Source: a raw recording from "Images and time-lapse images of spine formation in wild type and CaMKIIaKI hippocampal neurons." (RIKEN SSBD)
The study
The authors ask how CaMKIIalpha kinase activity and the small GTPase Rap1 regulate dendritic spines of mouse hippocampal neurons.

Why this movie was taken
It is one of three control sessions, set beside three with the CaMKII inhibitor KN93. It shows dendrites and spines in a dissociated culture (16-21 days in vitro, 37 C) expressing the Rap1 activity FRET sensor Raichu-Rap1. KN92, the inactive analogue of KN93, was added 30 min before imaging (10 uM, inferred); no stimulus during the movie is recorded. Colour is the background-subtracted YFP/CFP ratio, with inferred order dark blue (low Rap1 activity), light blue, cyan, green, yellow, orange, red, magenta, white (high). There is no colour bar; the numeric range, and whether movies share it, is unknown. Black is outside a CFP-threshold mask, so thin or dim processes can look broken or vanish, and edge ratios are noisy. Confocal, single panel, 9 frames, 30 min apart (0 to 4 h, per the archive; no printed clock), 0.0932 um per pixel, about 48 um across. Any z projection or alignment is not recorded.

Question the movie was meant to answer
How do the Rap1 sensor ratio and the dendritic spines behave over hours when CaMKII is not inhibited?

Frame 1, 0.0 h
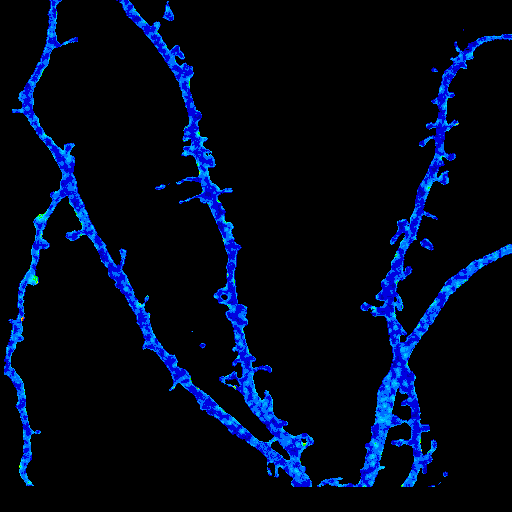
These are dendrites of mature cultured hippocampal neurons, studded with spines, the small actin-filled protrusions that carry most excitatory synapses. In such synapses, calcium entering through NMDA receptors activates CaMKII, which acts on regulators of small GTPases and so on spine actin. Rap1 cycles between GTP-bound and GDP-bound states. In other work its activation has been tied to AMPA receptor removal and to thinner or smaller spines. In Raichu-Rap1, GTP loading lets the sensor's Rap1 bind its Raf domain, raising YFP/CFP, so the ratio reports the local balance of activators and inactivators. With KN92 present, CaMKII should remain able to respond to the culture's own activity, and the movie asks how stable Rap1 and spines are over hours.

At the start, Rap1 activity sits near the low end of the scale in shafts and most spines, with no consistent step between them. The thick dendrite below the right-hand crossing reads slightly higher, as do two swellings on the thin left branch; isolated high edge pixels are probably noise. The dendrites carry mixed protrusions: stubby and headed spines, plus long, thin filopodium-like ones on the middle dendrite. Detached islands are probably spine heads whose necks fall below the mask.

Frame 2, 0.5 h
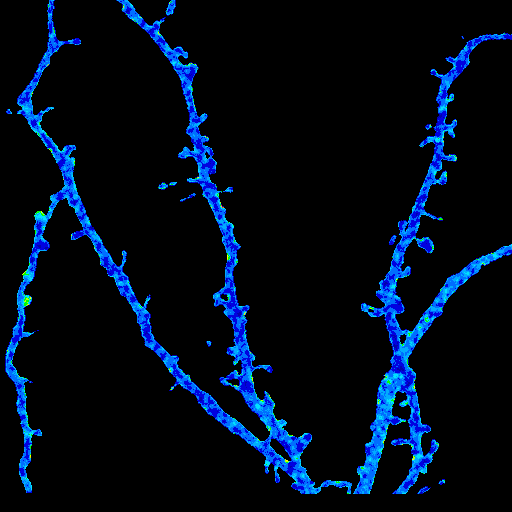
Spines are being remodelled along stable dendrites, which fits ongoing actin turnover under the culture's own activity. The left dendrite now carries a thin protrusion just below its upper bend, and the thin left branch has gained fine side processes along its lower half. On the middle dendrite, a low bump has become a distinct short spine. The detached head beside the right dendrite has grown on the mask and now meets the shaft by a neck, which identifies it as a spine, while the headed spine below the left fork looks slimmer; tilt or focus could contribute to both. The long filopodium-like processes on the middle dendrite persist as fragments, so their thin stretches have probably dropped below the mask rather than retracted.

Rap1 activity stays low but reads slightly higher in every shaft. Such an even rise could mean a small general gain in GTP-Rap1, or just focus drift or CFP fading faster than YFP. The upper high-ratio swelling on the thin branch persists; the lower one is now two spots, one farther along, so its contents may have moved.

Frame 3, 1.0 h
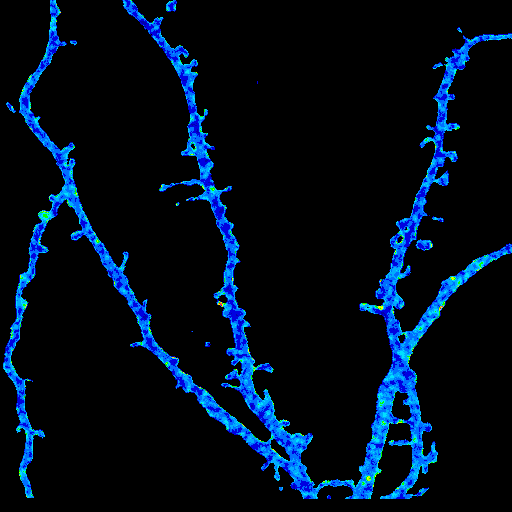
Thin protrusions are turning over within half an hour while most spines and all the shafts persist, probably as actin in these processes assembles and collapses. The left dendrite has lost most of the thin process that appeared below its upper bend, and the thin branch has lost a fine side process. A new thin protrusion stands at the left dendrite's lower bend, and a second short spine is now distinct just above the fork. The upper filopodium on the middle dendrite, broken into pieces until now, is continuous, supporting the view that its gaps were stretches dimmed below the mask. The spine head beside the right dendrite has lost its visible neck and given back about half of its enlargement, so fluctuation or focus explains at least part of that gain.

Rap1 activity remains low, with a slight further rise in nearly all shafts, least on the upper middle dendrite; focus drift or unequal fading remains possible. On the thin branch, the upper swelling still reads high but now bulges sideways, while the lower one has faded. Isolated high pixels beside a broken spine outline are probably edge noise.

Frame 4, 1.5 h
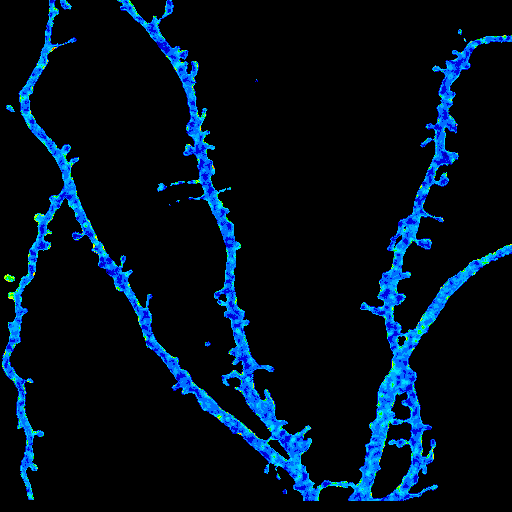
Dendrites keep most spines in place while thin protrusions continue to turn over, as expected if local actin assembly and collapse remodel single protrusions independently. The thin process at the left dendrite's lower bend has gone after appearing in only one frame, while a short spine now stands beside the headed one midway down that dendrite. The thin process between the two lower right dendrites now ends in a broader head, perhaps an early step toward a spine. The head beside the right dendrite is joined to the shaft by a neck once more, as at 0.5 h, so its separation at 1.0 h was a neck below the mask.

Rap1 activity stays low but has edged up again in the left, middle and thin branches, while the thick and curved dendrites have levelled off, which argues against steady activation there. On the thin branch, the upper swelling has become a rounder side protrusion with a lower-ratio centre. Farther down, two small bodies, one apparently detached, read high throughout. They could be spine heads with locally raised GTP-Rap1, but dim signal could also inflate their ratio.

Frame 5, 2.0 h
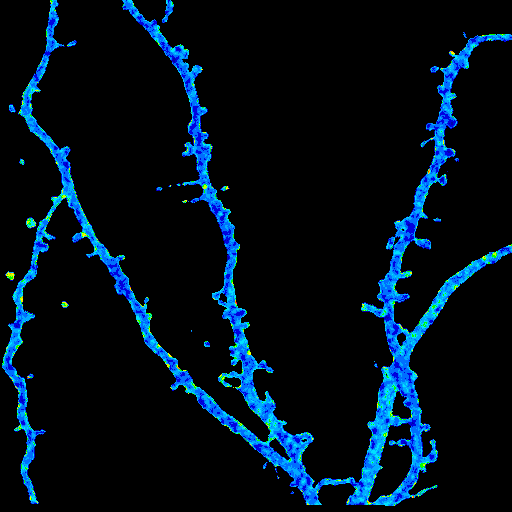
Thin protrusions keep retracting and emerging while the shafts and most headed spines hold, so the remodelling stays local to single protrusions. The left dendrite has lost the small spine beside the headed one above the fork and gained a thin process, about 1 µm long, below the headed spine past the fork. Midway down, its tall headed spine has shortened and the small spine beside that has gone. On the upper middle dendrite, two upright protrusions are now shorter. Its long filopodia have broken into smaller fragments and the upper one's tip has shrunk, from dimming or partial retraction. The thin process between the two lower right dendrites has a slimmer head, so its suggested step toward a spine is not supported.

Rap1 activity stays low, with a small further rise that is clearest in the thick and curved dendrites. The rounded high-ratio body on the thin branch now lies apart from it, the attached one lower down is gone, and two new isolated bodies have appeared. This weakens my reading of them as swellings or spine heads of this branch: they may be varicosities of a dim crossing axon, or shed fragments, and their ratio need not report spine Rap1.

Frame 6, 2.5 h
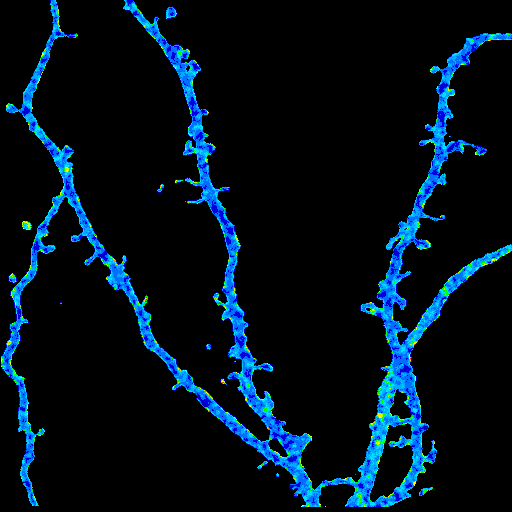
A spine on the right dendrite has probably sent out a thin actin-driven process, the largest single protrusion change so far. Where a squat, low-ratio spine stood with only a speck beyond it, a process about 2.5 µm long now extends from the spine and ends in a swollen tip. Filopodium-like outgrowths from spine heads are known in other hippocampal cultures (PMC3656002), though a previously dim neighbouring process rising above the mask could look similar. The outgrowth reads about as low as its parent spine, so it shows no sustained local Rap1 activation, though a brief pulse could fall between frames. Just above, a rounded spine head has become much smaller, by shrinkage or tilt.

On the left dendrite, the thin process that emerged past the fork half an hour ago now has a head on a neck, so a new spine is probably forming there at a low ratio. The head at that dendrite's upper bend now has a visible neck, and a hooked process on the lower middle dendrite has shortened, leaving a fragment.

Rap1 activity otherwise stays low and nearly level. Beside the thin branch, the upper isolated body is slightly smaller but reads higher, the lower keeps its size while its ratio falls, and the two smaller bodies have gone, so they remain poor evidence for spine Rap1.

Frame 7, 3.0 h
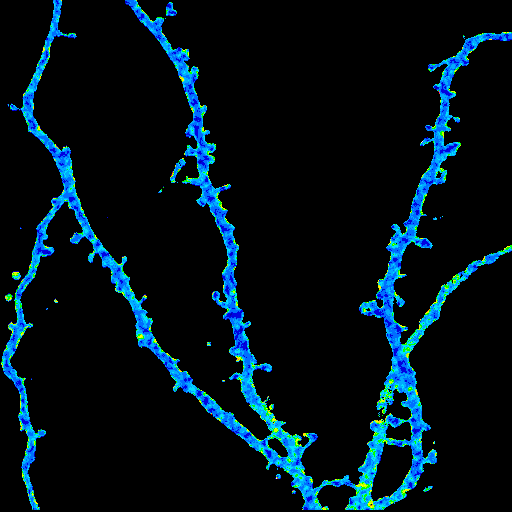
The spine on the right dendrite has lost the process it had sent out: only the elongated spine remains, still at a low ratio. Its thin extension was therefore transient, through actin collapse or dimming below the mask, and it left no lasting rise in Rap1 activity. On the middle dendrite, the lower filopodium has shortened to a stub, while a separate thin process about 2.5 µm long has appeared just above the upper one. Most headed spines persist, including the new one past the fork on the left dendrite, though the one at that dendrite's upper bend now has a much smaller head.

The thick dendrite below the crossing now has a ragged gap, and the curved dendrite looks thinner. With the thick dendrite's lower part still in place, they have probably lost focus or signal rather than been severed. Their higher ratio, and that of the fraying lower middle dendrite, is thus weak evidence for Rap1 activation; the better-resolved left and upper right shafts stay low, with at most a slight rise. Beside the thin branch, the upper isolated body is gone and two sit farther down. One of these has held its place since 1.5 h, so it is a lasting structure, perhaps a varicosity of a dim axon, rather than drifting material.

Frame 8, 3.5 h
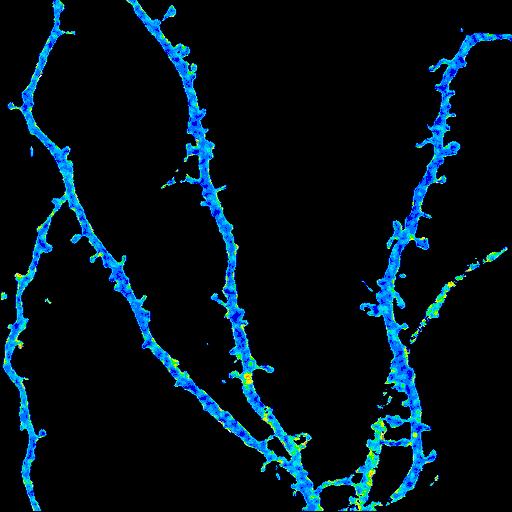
Spines on the well-resolved dendrites persist and keep changing shape, so structural remodelling continues one spine at a time. The right dendrite's spine that had sent out the transient process now has a rounded head at a low ratio, so it outlasted its extension. The spine at the left dendrite's upper bend again shows a clear head and neck, so its apparent shrinkage was reversible or due to focus. On the middle dendrite, the new thin process above the upper filopodium has dwindled to specks.

The curved dendrite is now broken into fragments, and the thick dendrite's gap has widened. Their ratio rises as their signal fails, which supports focus or signal loss over Rap1 activation, though local damage is not excluded. A small high-ratio patch inside the lower middle dendrite's shaft is harder to dismiss as edge noise; it could be local GTP-Rap1 or overlapping material, but that stretch is also thinning. Elsewhere Rap1 activity is still low, yet the better-resolved shafts read higher than at any earlier time. The values within them also scatter more, so part of this step may be noise. Beside the thin branch, the body that has held its place since 1.5 h now touches the shaft, so its identity remains unsettled.

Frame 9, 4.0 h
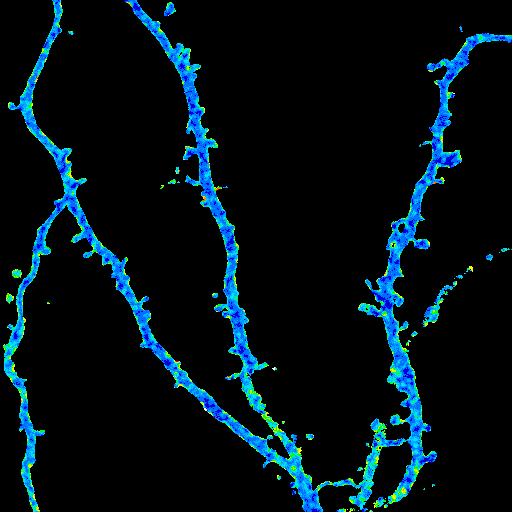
Spines on the right dendrite are still changing shape: the large rounded one on its upper part now has a broader, squared head, probably from actin rearrangement or a changed tilt, and its ratio is still low. Lower down, two protrusions now curl against the shaft, enclosing small gaps, while a slender spine opposite has shrunk to a nub. The thin fragment farther down now joins the shaft, so it was a dim protrusion. The left dendrite has a new short spine above the fork, and the spine that formed past the fork from 2.0 h is still there with its head.

The middle dendrite's high-ratio patch has gone, so it was not sustained Rap1 activation; the shaft below it has narrowed and frayed further. The curved and thick dendrites have dimmed further and their ratios have fallen, though they stay above where they began, so failing signal alone does not set the ratio. The body touching the thin branch is separate again. It has stayed within about 1 µm since 1.5 h, which suggests a persistent varicosity or a spine head with an unseen neck.

Over 4 h, Rap1 activity stays in the low part of the scale in well-resolved dendrites, climbing slowly to 3.5 h and easing back slightly now, while spines remodel; attributing either to CaMKII needs the KN93 sessions.

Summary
Dendritic spines are actin-supported compartments whose shape follows synaptic signalling. In other work, calcium activates CaMKII, which acts on regulators of small GTPases including Rap1. Raichu-Rap1 reports the local balance of Rap1 activation and inactivation.

Over 4 h the dendrites kept most headed spines while thin protrusions appeared and vanished, often between consecutive frames. The process at the left dendrite's lower bend appeared only at 1.0 h. The right dendrite's spine carried a process about 2.5 µm long only at 2.5 h, then had a rounded head by 3.5 h and a broad one at 4.0 h. Past the fork, the left dendrite put out a thin process at 2.0 h that had a head by 2.5 h and lasted to the end, so one new spine probably formed. The middle dendrite's long filopodia had shortened or fragmented by 4.0 h.

Rap1 activity stayed in the low part of the scale in well-resolved shafts and spines. It climbed gradually, by about one step of the colour scale between 0.0 and 3.5 h and fastest in the first hour, then eased slightly; unequal fading of CFP and YFP or focus drift could contribute. From 3.0 h the curved, thick and lower middle dendrites lost signal, making their ratios unreliable.

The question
The movie answers this partly. With CaMKII not inhibited, Rap1 activity showed no large activation in well-resolved dendrites, only a slow upward drift (compare 0.0, 1.0, 3.5 and 4.0 h). The other two KN92 sessions ended below their starting ratio, so this drift is not a shared behaviour of control cells. Spines remodelled one by one: most headed spines held, thin processes turned over, and single spines formed or shortened; I did not count them, so net gain or loss is open. The frames at 2.0, 2.5, 3.0 and 4.0 h show this best.

Brief Rap1 pulses could fall between frames, small spines sit near the mask limit, and the ratio has no numeric scale. KN92 sessions alone cannot show that CaMKII causes either behaviour; that needs comparison with the KN93 sessions.

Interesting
1. One spine on the right dendrite extended a process (2.5 h), lost it, then broadened its head (3.5 to 4.0 h) at a low ratio; its projected area roughly doubled from 2.0 to 4.0 h. Sustained Rap1 activation may be unnecessary for enlargement, or low Rap1 may permit it. Confidence is moderate for the shape change and low for the link. Glutamate uncaging with minute-scale FRET z-stacks, plus constitutively active Rap1, would test it.

2. The smooth curved dendrite and the thick dendrite faded together from 3.0 h, while the spiny dendrite crossing them stayed mostly intact. They may be one neurite passing through the crossing, which is losing focus or degenerating. The lower middle dendrite narrowed over the same period, which favours a focus change. Confidence is low. Z-stacks with a second cell fill and a viability dye would separate these.

3. Small bodies with a raised ratio appeared apart from the thin branch from 1.5 h. Their number changed, but one stayed within about 1 µm until 4.0 h. They could be axonal varicosities, spine heads with unseen necks or shed fragments. Confidence is low. Faster imaging with axonal and membrane markers and a Rap1-insensitive sensor would identify them and check the ratio.

